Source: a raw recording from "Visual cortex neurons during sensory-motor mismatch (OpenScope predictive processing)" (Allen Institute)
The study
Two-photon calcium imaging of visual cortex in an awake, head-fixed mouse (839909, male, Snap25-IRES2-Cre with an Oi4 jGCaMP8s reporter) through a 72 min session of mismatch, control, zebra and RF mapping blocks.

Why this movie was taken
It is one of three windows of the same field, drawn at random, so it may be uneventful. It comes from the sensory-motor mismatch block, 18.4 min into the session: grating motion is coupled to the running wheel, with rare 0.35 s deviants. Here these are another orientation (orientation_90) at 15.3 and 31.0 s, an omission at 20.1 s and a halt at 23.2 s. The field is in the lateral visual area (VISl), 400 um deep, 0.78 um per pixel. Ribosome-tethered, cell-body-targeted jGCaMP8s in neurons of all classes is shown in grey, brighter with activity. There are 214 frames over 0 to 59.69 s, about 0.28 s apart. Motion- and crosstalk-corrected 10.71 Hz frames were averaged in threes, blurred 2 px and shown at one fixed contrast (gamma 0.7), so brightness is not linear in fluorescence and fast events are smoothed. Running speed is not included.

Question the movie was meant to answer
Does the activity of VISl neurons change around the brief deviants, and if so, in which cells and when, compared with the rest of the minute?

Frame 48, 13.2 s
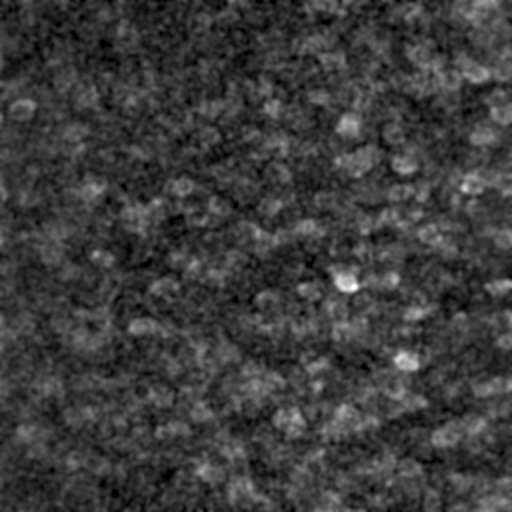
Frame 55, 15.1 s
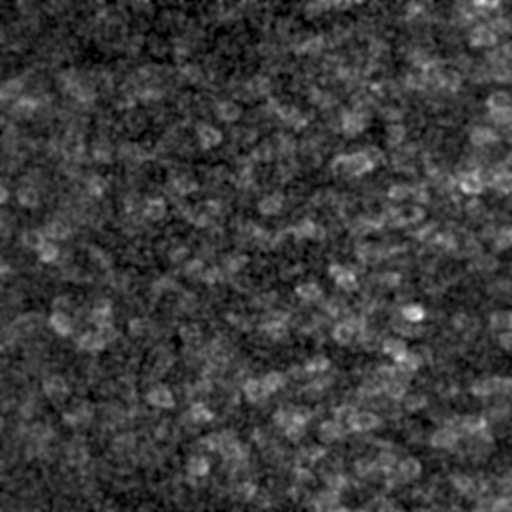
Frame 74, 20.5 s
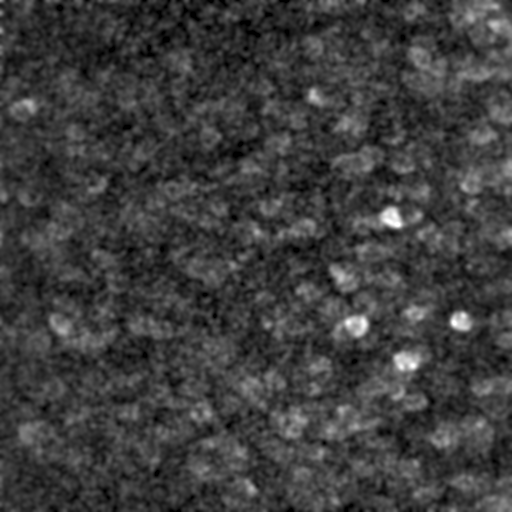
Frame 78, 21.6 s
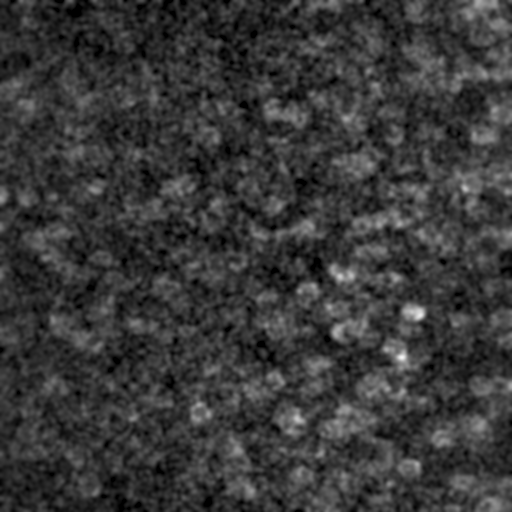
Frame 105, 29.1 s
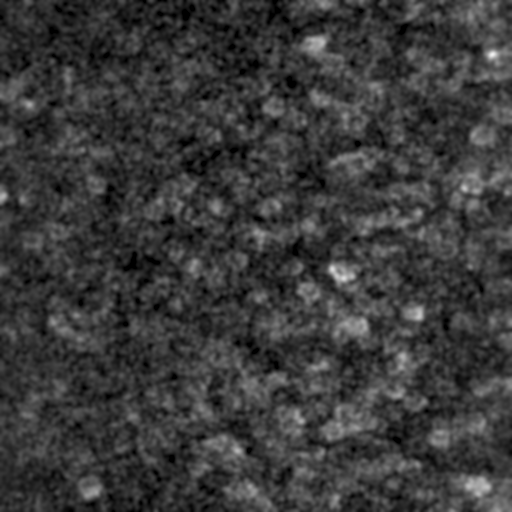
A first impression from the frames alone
One small neuron brightens only after the two orientation changes. From the frame-by-frame notes (the contact sheets skip these instants): it peaks at 15.7 s and 31.4 s, about 0.4 s after each orientation change, fades within about 0.3 s, and shows no other transient this minute. The notes also record responses at all three orientation changes in two other minutes, two of them open-loop, and none at omissions or halts. Inference: orientation preference is the simplest cause. Novelty or release from adaptation remains possible. Open-loop responses argue against a pure sensorimotor mismatch signal.

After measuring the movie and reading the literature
Few neurons answer changes in grating orientation
One dim neuron in a mouse's lateral visual area brightened after all five brief changes in grating orientation and after none of two halts and, apart from one weak frame, none of five omissions; about eight other spots also responded to all five changes, and ordinary orientation preference is the likely but untested reason.

What cannot be tested comes first. The 90-degree grating appears in these windows only as a rare deviant, so nothing here separates orientation preference from release from adaptation or surprise. The control blocks, running speed and unaveraged traces are not available.

What is seen is solid. A search of the whole field, given no location, put one dim site first for brightening after both orientation changes. It peaks 0.39 s after each onset, at z 8.6 and 10.9. The other two windows are held-out tests and give z 14.6, 6.4 and 7.2, the last two in open loop. So it responds at 5 of 5 changes, and at z>4 to 0 of 5 omissions and 0 of 2 halts. One omission is followed by a single z 3.0 frame. Its weakest response (5.77) far exceeds the best value anywhere in the field at random times (1.62).

Several measurements go against the first reading. The cell is not alone: 12 sites, about nine cells after merging, pass at all five changes, against one for the five omissions. These others are mixed: one at (438,288) has 10 of its 14 bright frames away from changes, and one at (158,186) also averages 1.66 after omissions. I therefore claim orientation-change selectivity for the target cell, not for the group. The first response lasts over a second, and the cell is not shown to be small. The image's match to its mean dips at orientation changes, which could hint at movement, but equally poor frames elsewhere leave the cell flat, with means of -0.06 to 0.02 dF/F. In-plane shifts are ordinary. Averaging and blurring soften timing but could not make a soma-sized brightening at five separate events. Axial movement and the upstream corrections cannot be checked directly.

The likely cause, by inference, is tuning to this orientation. The summed response is the same at a repeat 3.1 s later (0.88, 0.91), and open-loop responses make pure sensorimotor mismatch unlikely. Closed-loop responses are slightly larger (0.90-1.23), which leans the other way, but it is three trials against two.

The nearest paper I opened, PMC12803279, finds that 25-33% of V1 neurons respond at onset to a given orientation and about half of the on-responsive ones to one orientation only. PMC8655498 shows V1 perturbation responses without coupling, following orientation preference. Lateral areas are known to be orientation-selective (PMC9804142, abstract). What remains new is one further case, in a lateral area. It would matter only if the same orientation, when frequent, failed to drive this cell.

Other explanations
1. Release from adaptation, or orientation-specific deviance on top of tuning (0.20 as a necessary component): not excluded by any test available. The undiminished 3.1 s repeat is weak evidence against.
2. Pure sensorimotor mismatch (0.02): 2 of 2 open-loop changes evoke responses.
3. General surprise or arousal (0.02): 0 of 5 omissions and 0 of 2 halts at z>4. Off-event correlation with whole-field brightness is only 0.19, -0.01 and 0.20.
4. Focus or motion artefact (0.01): frame-to-mean correlation does dip at orientation events (0.766 to 0.83 against medians 0.826-0.856), and the lowest frame of window 3 is at one. But in the 15 lowest-correlation frames away from changes the cell averages 0.00, 0.02 and -0.06 dF/F, maximum 0.27, against 1.25-2.78 at events. Axial motion specific to orientation changes cannot be measured directly.

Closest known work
Nearest opened: PMC12803279 (passages). V1 neurons in a global/local oddball; 25-33% give on-responses to a given orientation and about 53% of on-responsive neurons respond to only one. Same: single-orientation responders to rare gratings. Differs: V1, sequences, a random-orientation control. Left as new here: only the lateral area and the 5-of-5 pattern across closed and open loop in one mouse.
PMC8655498 (passages): V1 flow-perturbation responses occur without coupling and follow preferred orientation. Same logic; halts, V1.
PMC10632662 (passages): mismatch should be judged closed loop against open-loop running; not possible here without running speed.
PMC13648692 (passages): V1 silicon-probe oddball with flip-flop and many-standards controls.
PMC9804142 (abstract only): LM and AL neurons are orientation-selective. 
PMC7137737 (abstract only): review separating adaptation from deviance detection.

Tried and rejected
My first draft counted four omissions; there are five, so the two comparisons are matched at five events. The a check null was on a 3-px grid and slightly low; redone at full resolution. Rejected: duplicates, saturation, in-plane shift, chance selection, low-correlation or bright frames in general. Neighbour dimming: a dark patch appears beside the cell in difference images, summed dF/F -0.16, -0.10, -0.15, -0.16, -0.02 at (477,209) at the five changes. It is small, that cell fluctuates by tens of percent in window 2, and I did not test it; over-subtraction by the crosstalk correction is possible. Not runnable: unaveraged traces, control blocks, running.
Display processing: averaging in threes and blur cannot create a brightening locked to 5 of 5 events at one place, but they spread timing by about 0.28 s and mix nearby pixels, so latency, decay and amplitude are approximate. Motion or crosstalk correction could not be checked from the displayed frames. The three one-minute excerpts hide responses in the rest of the session, so reliability is known for 5 events only.

